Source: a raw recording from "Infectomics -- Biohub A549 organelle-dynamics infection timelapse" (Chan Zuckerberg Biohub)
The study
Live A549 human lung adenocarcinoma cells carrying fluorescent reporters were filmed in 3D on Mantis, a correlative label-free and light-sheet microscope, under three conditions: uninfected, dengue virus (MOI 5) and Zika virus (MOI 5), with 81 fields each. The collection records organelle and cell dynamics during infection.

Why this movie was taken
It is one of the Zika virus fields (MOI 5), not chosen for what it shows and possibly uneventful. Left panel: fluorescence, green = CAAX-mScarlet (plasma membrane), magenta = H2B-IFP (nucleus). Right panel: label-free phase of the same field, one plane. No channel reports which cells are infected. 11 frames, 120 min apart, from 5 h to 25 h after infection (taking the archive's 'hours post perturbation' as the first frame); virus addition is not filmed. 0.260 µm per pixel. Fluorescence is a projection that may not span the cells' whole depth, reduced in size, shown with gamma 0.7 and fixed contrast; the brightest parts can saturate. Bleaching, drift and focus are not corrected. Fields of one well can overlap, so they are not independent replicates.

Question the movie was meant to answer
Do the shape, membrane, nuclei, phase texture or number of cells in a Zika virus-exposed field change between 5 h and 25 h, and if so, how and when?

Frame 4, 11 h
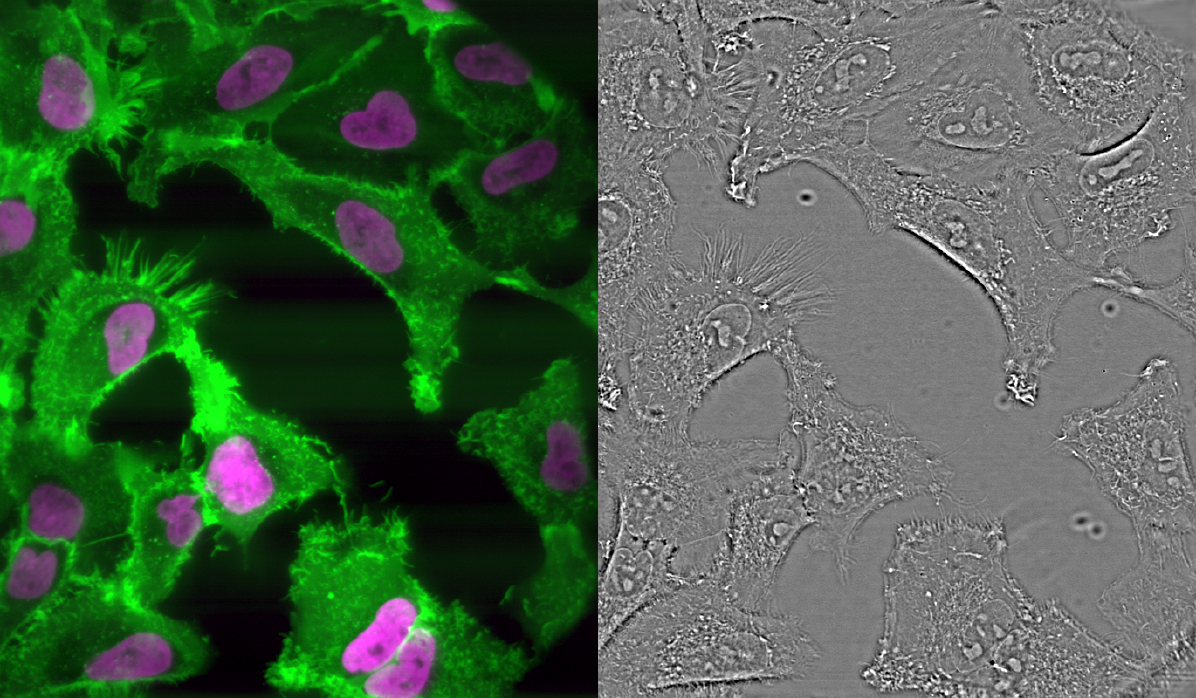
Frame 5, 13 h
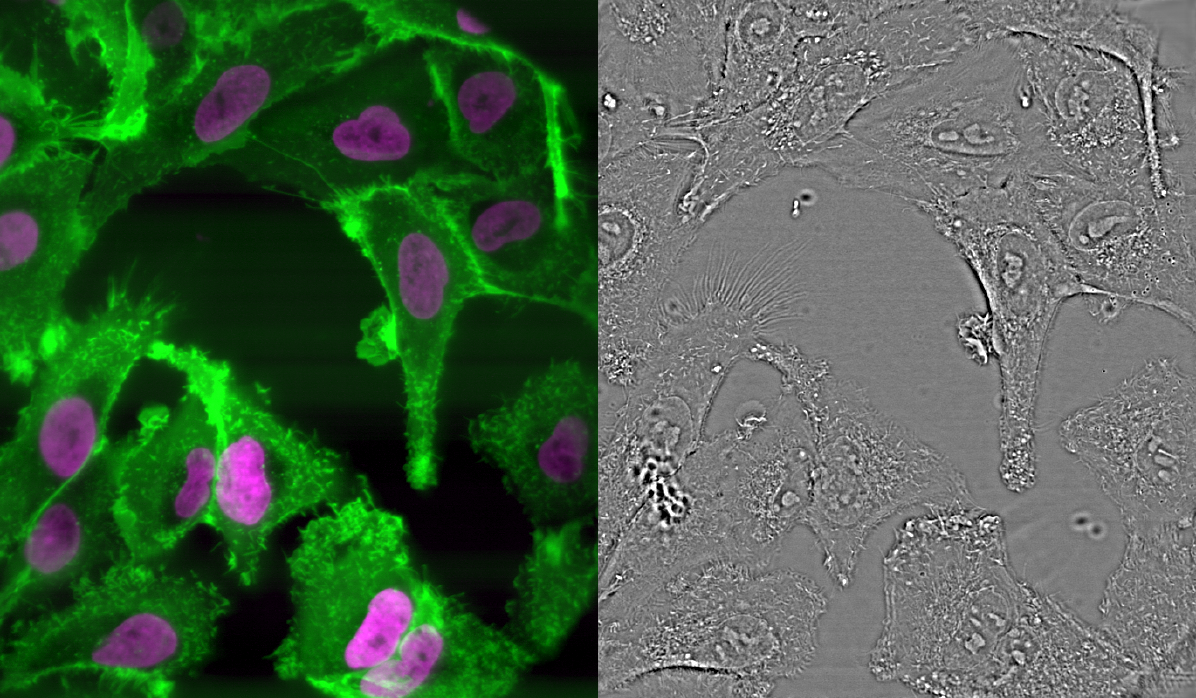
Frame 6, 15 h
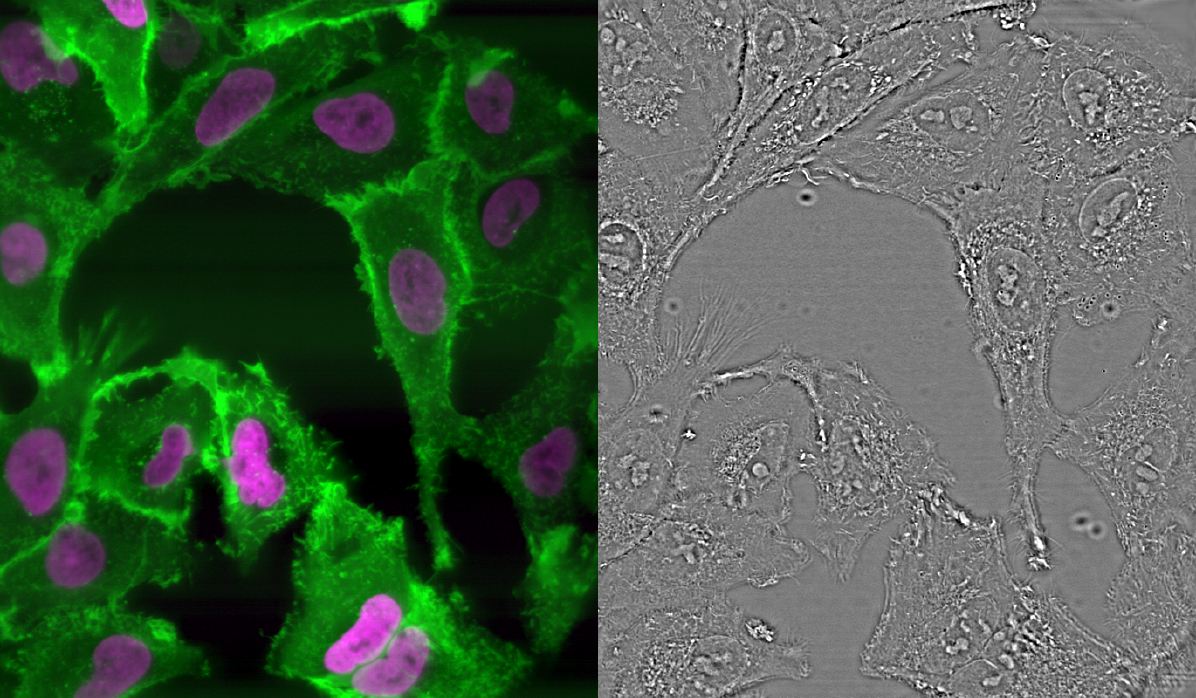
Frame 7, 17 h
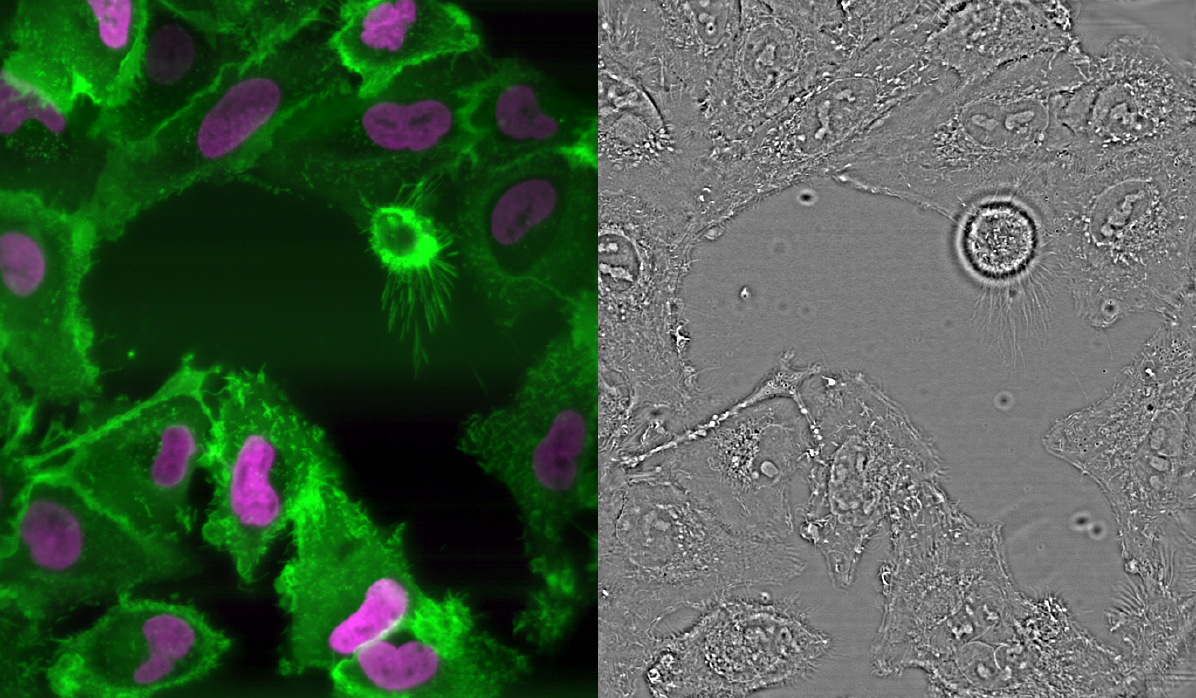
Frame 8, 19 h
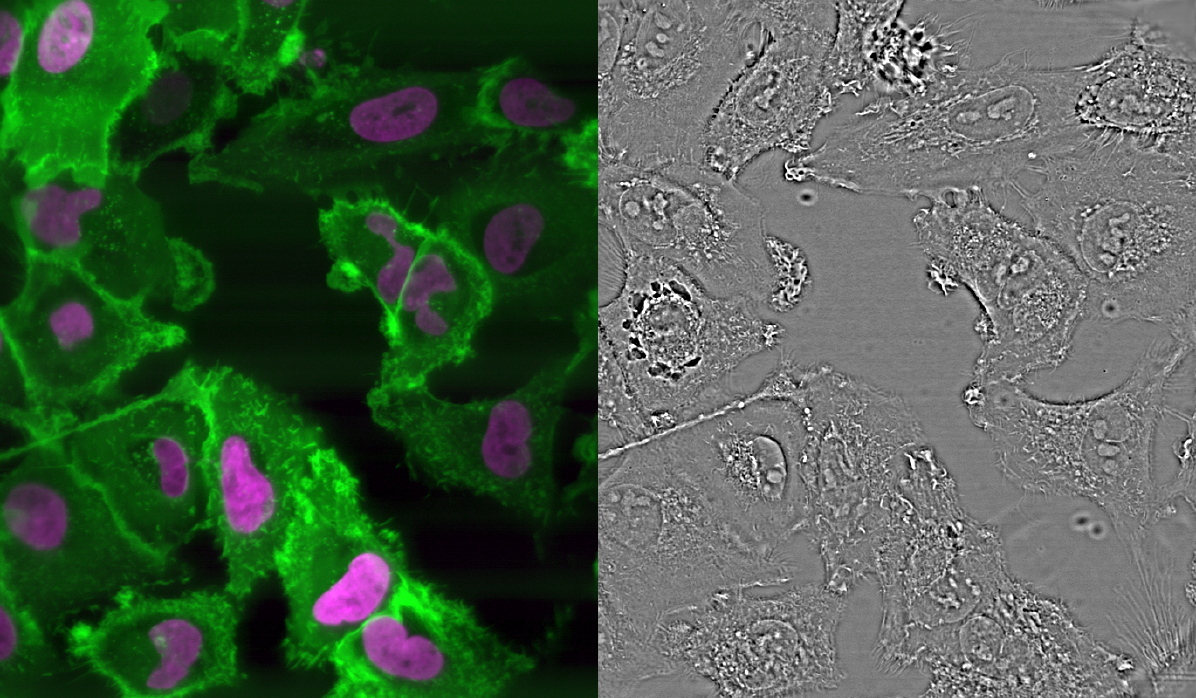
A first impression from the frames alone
H2B strand links unequal sister nuclei for about 14 h. Seen: after the 9 h mitosis, a fine H2B thread joins the two interphase nuclei at 11 h and from 15 to 25 h, while both cells spread, shift and hold a CAAX-rich border. At 13 h the nuclei are too close to judge it. The larger nucleus holds about four times the H2B of the smaller. At 15 h the thread meets the waist of the large nucleus and a pointed corner of the small one. Known: nuclei joined by chromatin bridges are under tension in other human cells (PMC12528419). Inference: the thread is a load-bearing chromatin bridge that resists breakage, with strongly uneven segregation. Delayed abscission is possible.

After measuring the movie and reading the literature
A chromatin thread joins unequal sister nuclei
In one cell pair, after a lopsided division, a thin thread of histone-labelled material was seen between a large and a small nucleus in seven of eight frames over about 14 hours, much like known chromatin bridges; that it carries load or is caused by Zika virus was not shown.

No DNA stain, z-stack or cutting experiment is available, so chromatin identity, 3D continuity and load are inferred or untested. The count is one cell pair, with the strand in 7 of 8 frames.

Within that limit the observation holds. At 9 h a cell with a very bright nucleus has rounded into metaphase; at 11 h a large bright and a small dim nucleus lie in its place, with projected H2B of 3315 against 3050 before division. This supports sisterhood, though anaphase was not filmed. A strand joins them at 11 h and from 15 to 25 h; 13 h is unreadable. After removing row stripes and membrane bleed-through, its median is 0.049-0.147, and the same path placed elsewhere never matched it in 7 of 7 frames; parallel paths nearby are much dimmer. The weakest uncorrected pixels do overlap the brightest bleed-through, and the 11 h gap is only 1.2 um, so the firm part is the ten hours from 15 to 25 h. Projection could still overlay two separate threads. The H2B split of 3.6-4.9 to one exceeds the 1.04-1.51 of the control readings, some of which are presumed sisters.

A spontaneous chromatin bridge after unequal segregation explains this best. Load-bearing is not supported. In PMC12528419, bridged nuclei in cytokinesis elongate along the bridge; here both elongate across it in 7 of 7 frames, though control pairs can look similar. The strand is most bowed when longest, possibly round the membrane border, and the mother already had a pointed tip. The corner on the small nucleus in some frames is the evidence in favour. The strand's H2B share is 0.25-0.31% from 15 h but about 0.09% at 11 h, so I claim no constancy. Delayed abscission cannot be judged.

Nothing ties it to Zika virus. One of five other movies, an uninfected field, shows a pointed bright nucleus linked to a small dim one at 7 h, about 20:1 in approximate H2B; its sisterhood and lifetime are unknown. None of five repeats the long-lived thread.

The duration is ordinary. An H2B-labelled bridge lasting all 12 h of filming is shown in PMC13258145, and induced bridges have a median lifetime near 10 h in PMC7347108. What remains is one example in A549 with very unequal sisters: seen and confirmed, known in kind, with its mechanics untested.

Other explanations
1. CAAX bleed-through, membrane fold, stripe or glow of two bright nuclei: tested and rejected, 0 matches among at least 12,271 placements in each of 7 frames; about 0.02.
2. Threads from each nucleus that overlap only in projection: cannot be tested without z; about 0.04.
3. Extrachromosomal H2B at an intercellular bridge (PMC6912571, not opened): not excluded without DNA stain; about 0.05.
4. Neighbours rather than sisters: unlikely, since the bright cell is replaced by a mitosis and then the pair, with H2B conserved; about 0.03.
5. Unequal H2B from projection depth: could alter the ratio, which ranges 3.6-4.9; nuclear area also differs about two-fold.
6. Zika effect as cause: cannot be tested with n = 1 and no infection marker; a similar link occurs in an uninfected field.
7. Load-bearing tether (an added claim about the bridge, not an alternative to it): not supported, not excluded; about 0.2.

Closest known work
Nearest: PMC13258145 (opened in passages): H2B-mCherry chromatin bridges in MDA-MB-231 and HeLa, with one shown persisting through 12 h of filming. Same: H2B-labelled bridge between daughter nuclei for many hours. Differs: induced by Reversine, other cell lines, 10 min sampling.
PMC7347108 (opened in passages): induced bridges with median lifetime about 10 h from the end of mitosis, mean lengths about 140-150 um before breakage or mitosis; breakage needs actomyosin, and short micropatterns were compared for lifetime. Differs: GFP-BAF, induced; here apparently spontaneous, 5-9 um gap.
PMC12528419 (opened in passages): bridged nuclei elongated parallel to the bridge, x/y > 1, in cytokinesis. Here the opposite orientation.
PMC8505897 (opened in passages): most bridges break in mitosis, some reach interphase.
PMC5180086 (opened in passages): abnormal mitoses in Zika-infected neural progenitors; no long bridge in the passages read.
PMC6912571 (not opened): extrachromosomal H2B at the intercellular bridge.
Left as new: only a single untreated-looking A549 example, with about 4:1 sisters and nuclei elongated across the strand.

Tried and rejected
Bleed-through, drift (under 1 px per step, about 8 and 10 px between frames 9 and 10), stripe, glow and random-placement tests: none explains the strand. Constant H2B share: dropped as a general claim because frame 4 does not fit. First ridge scan failed and was rerun: main strand recovered in 7 of 7 visible frames, plus a short link at 7 h between sisters of the 5 h mitosis in the same field, and false hits on lobed or dim nuclei. That sister pair is therefore not an unbridged control at 7 h. Control pairs mis-segment in several frames. The 17 h mitosis in the main field gave lobed nuclei pressed against a CAAX line, abnormal but no thread between separated nuclei. Searches on A549 bridges and Zika division defects found no closer A549 case.

